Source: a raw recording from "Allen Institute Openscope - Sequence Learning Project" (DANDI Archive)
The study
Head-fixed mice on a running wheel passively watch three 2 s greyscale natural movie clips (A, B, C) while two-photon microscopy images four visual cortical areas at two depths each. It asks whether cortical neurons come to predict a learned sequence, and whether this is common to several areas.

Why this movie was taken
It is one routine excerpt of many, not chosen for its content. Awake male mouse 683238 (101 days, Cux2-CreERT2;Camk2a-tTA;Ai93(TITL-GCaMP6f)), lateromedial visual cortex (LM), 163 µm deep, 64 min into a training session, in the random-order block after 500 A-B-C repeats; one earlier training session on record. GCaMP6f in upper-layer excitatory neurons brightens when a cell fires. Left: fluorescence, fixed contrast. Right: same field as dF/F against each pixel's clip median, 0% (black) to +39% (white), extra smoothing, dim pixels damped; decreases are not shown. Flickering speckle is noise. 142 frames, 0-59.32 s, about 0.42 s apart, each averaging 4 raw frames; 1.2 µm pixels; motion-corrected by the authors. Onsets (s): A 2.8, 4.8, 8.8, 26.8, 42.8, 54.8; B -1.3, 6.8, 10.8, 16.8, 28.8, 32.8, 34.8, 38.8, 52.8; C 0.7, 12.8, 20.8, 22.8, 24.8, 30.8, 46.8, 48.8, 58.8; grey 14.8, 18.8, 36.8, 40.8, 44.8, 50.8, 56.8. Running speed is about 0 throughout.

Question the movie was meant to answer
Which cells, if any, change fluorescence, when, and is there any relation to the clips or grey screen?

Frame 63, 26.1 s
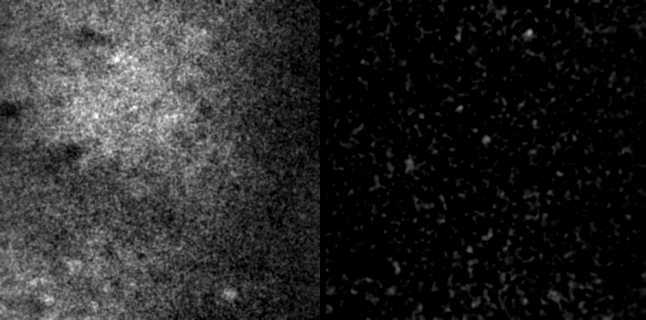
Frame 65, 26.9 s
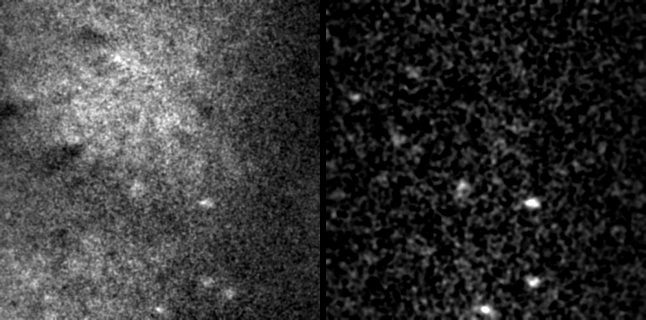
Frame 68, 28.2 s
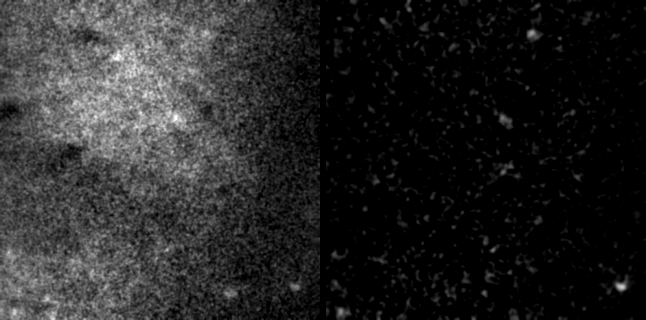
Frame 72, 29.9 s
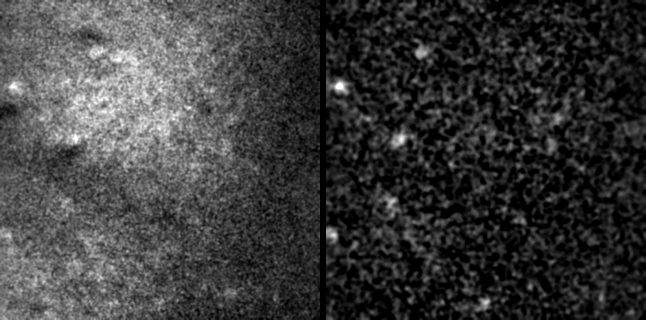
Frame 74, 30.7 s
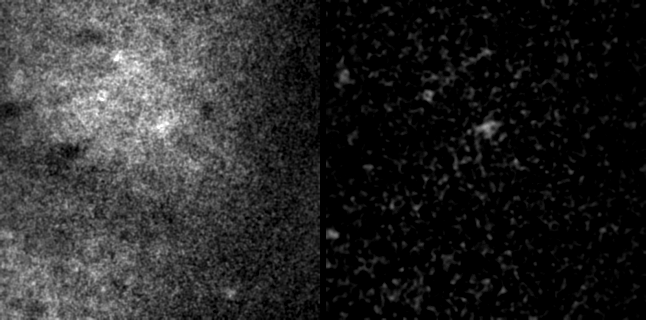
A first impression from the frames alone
A possible end-of-C neuron that fires whatever stimulus follows. Frames: the burster's neighbour is bright at 26.9 s (C to A) and 48.8 s (C to C) at the same site. The notes also report a small neuron beside the burster at 24.8 s (C to C) and at 50.9 s (C to grey). All four fall at about 2.0-2.1 s after C onset. The notes and summary treated these events separately and concluded that no cell follows C reliably. Inference: this may be the C counterpart of the end-of-B neuron, driven by the last part of C or by its disappearance. It is unreliable: four of eight completed Cs at best, and the 24.8 and 50.9 s site matches rest on descriptions.

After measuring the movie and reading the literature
A neuron that marks the end of one clip
In a mouse watching short film clips in random order, one visual-cortex cell fired strongly at 3 of 8 endings of clip C and at no other time in that minute, and a cell at the same place did so at 2 of 8 endings two days later.

What is missing comes first. The cause could not be tested: the clip images, a session before training and the rest of this session were not available. On this one-minute movie alone the locking is moderate and would not survive correction over all 59 sites.

What is seen: a small cell, 34 µm from a bright burster and uncorrelated with it, has three events in the minute, at 26.9, 48.8 and 50.9 s (z 9.5, 11.8, 12.9). All three fall at the end of C, before A, C and grey. The fourth proposed event, at 24.8 s, is the burster's own decay. So the cell responds at 3 of 8 C ends. Motion and brightness do not explain it.

The useful test is the same mouse two days later. The field matches and a cell lies at the matching place. It fires strongly at 2 of 8 C ends and weakly at 4 more; nothing after A, B or grey passes z 1.6. At the site and phase fixed beforehand, p=0.0005, or 0.007 by shifting the trace. One small off-time rise, z 3.3 at 42.1 s, goes against perfect selectivity. In total, 5 of 5 strong events fall at C ends, but 11 of 16 C ends have none. The day-100 movie has none at 8. It is noisier and dimmer, with few events in any site, yet a full-sized event might have shown, so it counts mildly against a stable response.

The following stimulus is not the trigger. The two day-103 events begin at or just before the boundary, too early for a response to C's disappearance with a delay near 90 ms. The last moments of C are the simplest inferred trigger. The main-movie onsets alone would allow either.

Could processing have made it? The events are in the left fluorescence panel, so the dF/F baseline did not create them. Four-frame averaging cannot create an event but blurs onset by up to 0.42 s. The excerpt limits the count, and picking this cell from many inflates significance; the day-103 test answers that.

The cell is ordinary in its field: 17 of 59 sites prefer one clip moment, and 10 of 16 testable ones keep it on day 103 at uncorrected p<0.05. In other mice an AM movie shows many (27 of 65) and a PM movie chance level (3 of 70).

The nearest known result is PMC8397750: sparse, precisely timed, unreliable episodes in V1, kept over weeks. What remains new is one LM example before three different successors. A learned end-of-sequence signal is not excluded; its only hint, a preference for C to A (3 of 5 against 2 of 11), is not significant (p=0.24).

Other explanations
1. OFF response to C's disappearance or the cut (about 15%). For: three main-movie onsets (-0.1 to +0.26 s) alone allow it. Against: the two day-103 onsets. Ends of A, B and grey give nothing (0 of 44 above z 2.3 in two movies), so it would have to be specific to C.
2. Learned signal for sequence end or for expected A (about 10%). For: strong at 3 of 5 C to A against 2 of 11 other C ends, not significant (Fisher p=0.24); absent on day 100, the first training session on record, present on days 101 and 103. Against: strong at C to C and C to grey, absent at C to A at 2.8 s; day 100 also followed 500 A-B-C repeats and shows few events in any ROI. Untested: no session before training was available.
3. Response to the following stimulus: rejected; A, C and grey not preceded by C give z at most 1.5 in 26 cases.
4. Bleed-through, motion, flicker: rejected for the three events, but bleed or decay of the burster explains the claimed 24.8 s event.
5. Chance selection among cells and phases (about 5%): possible on the main movie alone; made unlikely by day 103.

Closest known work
Nearest: PMC8397750 (opened at matching passages): mouse V1, repeated natural movie clips; sparse, temporally precise, stochastic spiking episodes (median 0.66 s), stable in time with gain varying across weeks. Same: brief unreliable response at one clip moment, kept across days. Differs: V1 not LM; no randomised clip order or successor comparison in the passages read.
PMC10619982 (opened at matching passages): movie-fields in 97% of LGN/V1/AM-PM neurons; AM-PM latency about 91 ms. Differs: electrophysiology, one movie, passages read cover AM-PM, not LM.
PMC10849505 (opened at matching passages): multi-day ABCD gratings, V1 L2/3; raised activity when an expected element is omitted, no significant substitution error. Relevant to the learned rival; other stimuli and area.
PMC8397766 (opening of abstract only): V1 responses to natural movies drift across sessions.
Left as new: one LM cell whose response at the end of C comes before three different successors. That is an example, not a new principle.

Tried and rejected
24.8 s event as this cell. Bleed-through, motion, flicker. Successor-onset response. Preference for C to A (p=0.24). Day-100 movie as uninformative: I first judged it so, but measured noise is 22% of baseline grey level against events of about 130-165% elsewhere, so a full-sized event should show if contrast and focus were equal, which they are not (raw contrast range 451 units against 1476 in the main movie; only 2 ROIs in the listed output have any event above z 5). With a 5 of 16 response rate, 0 of 8 has a chance near 0.05 (arithmetic), so it counts mildly against a stable response.

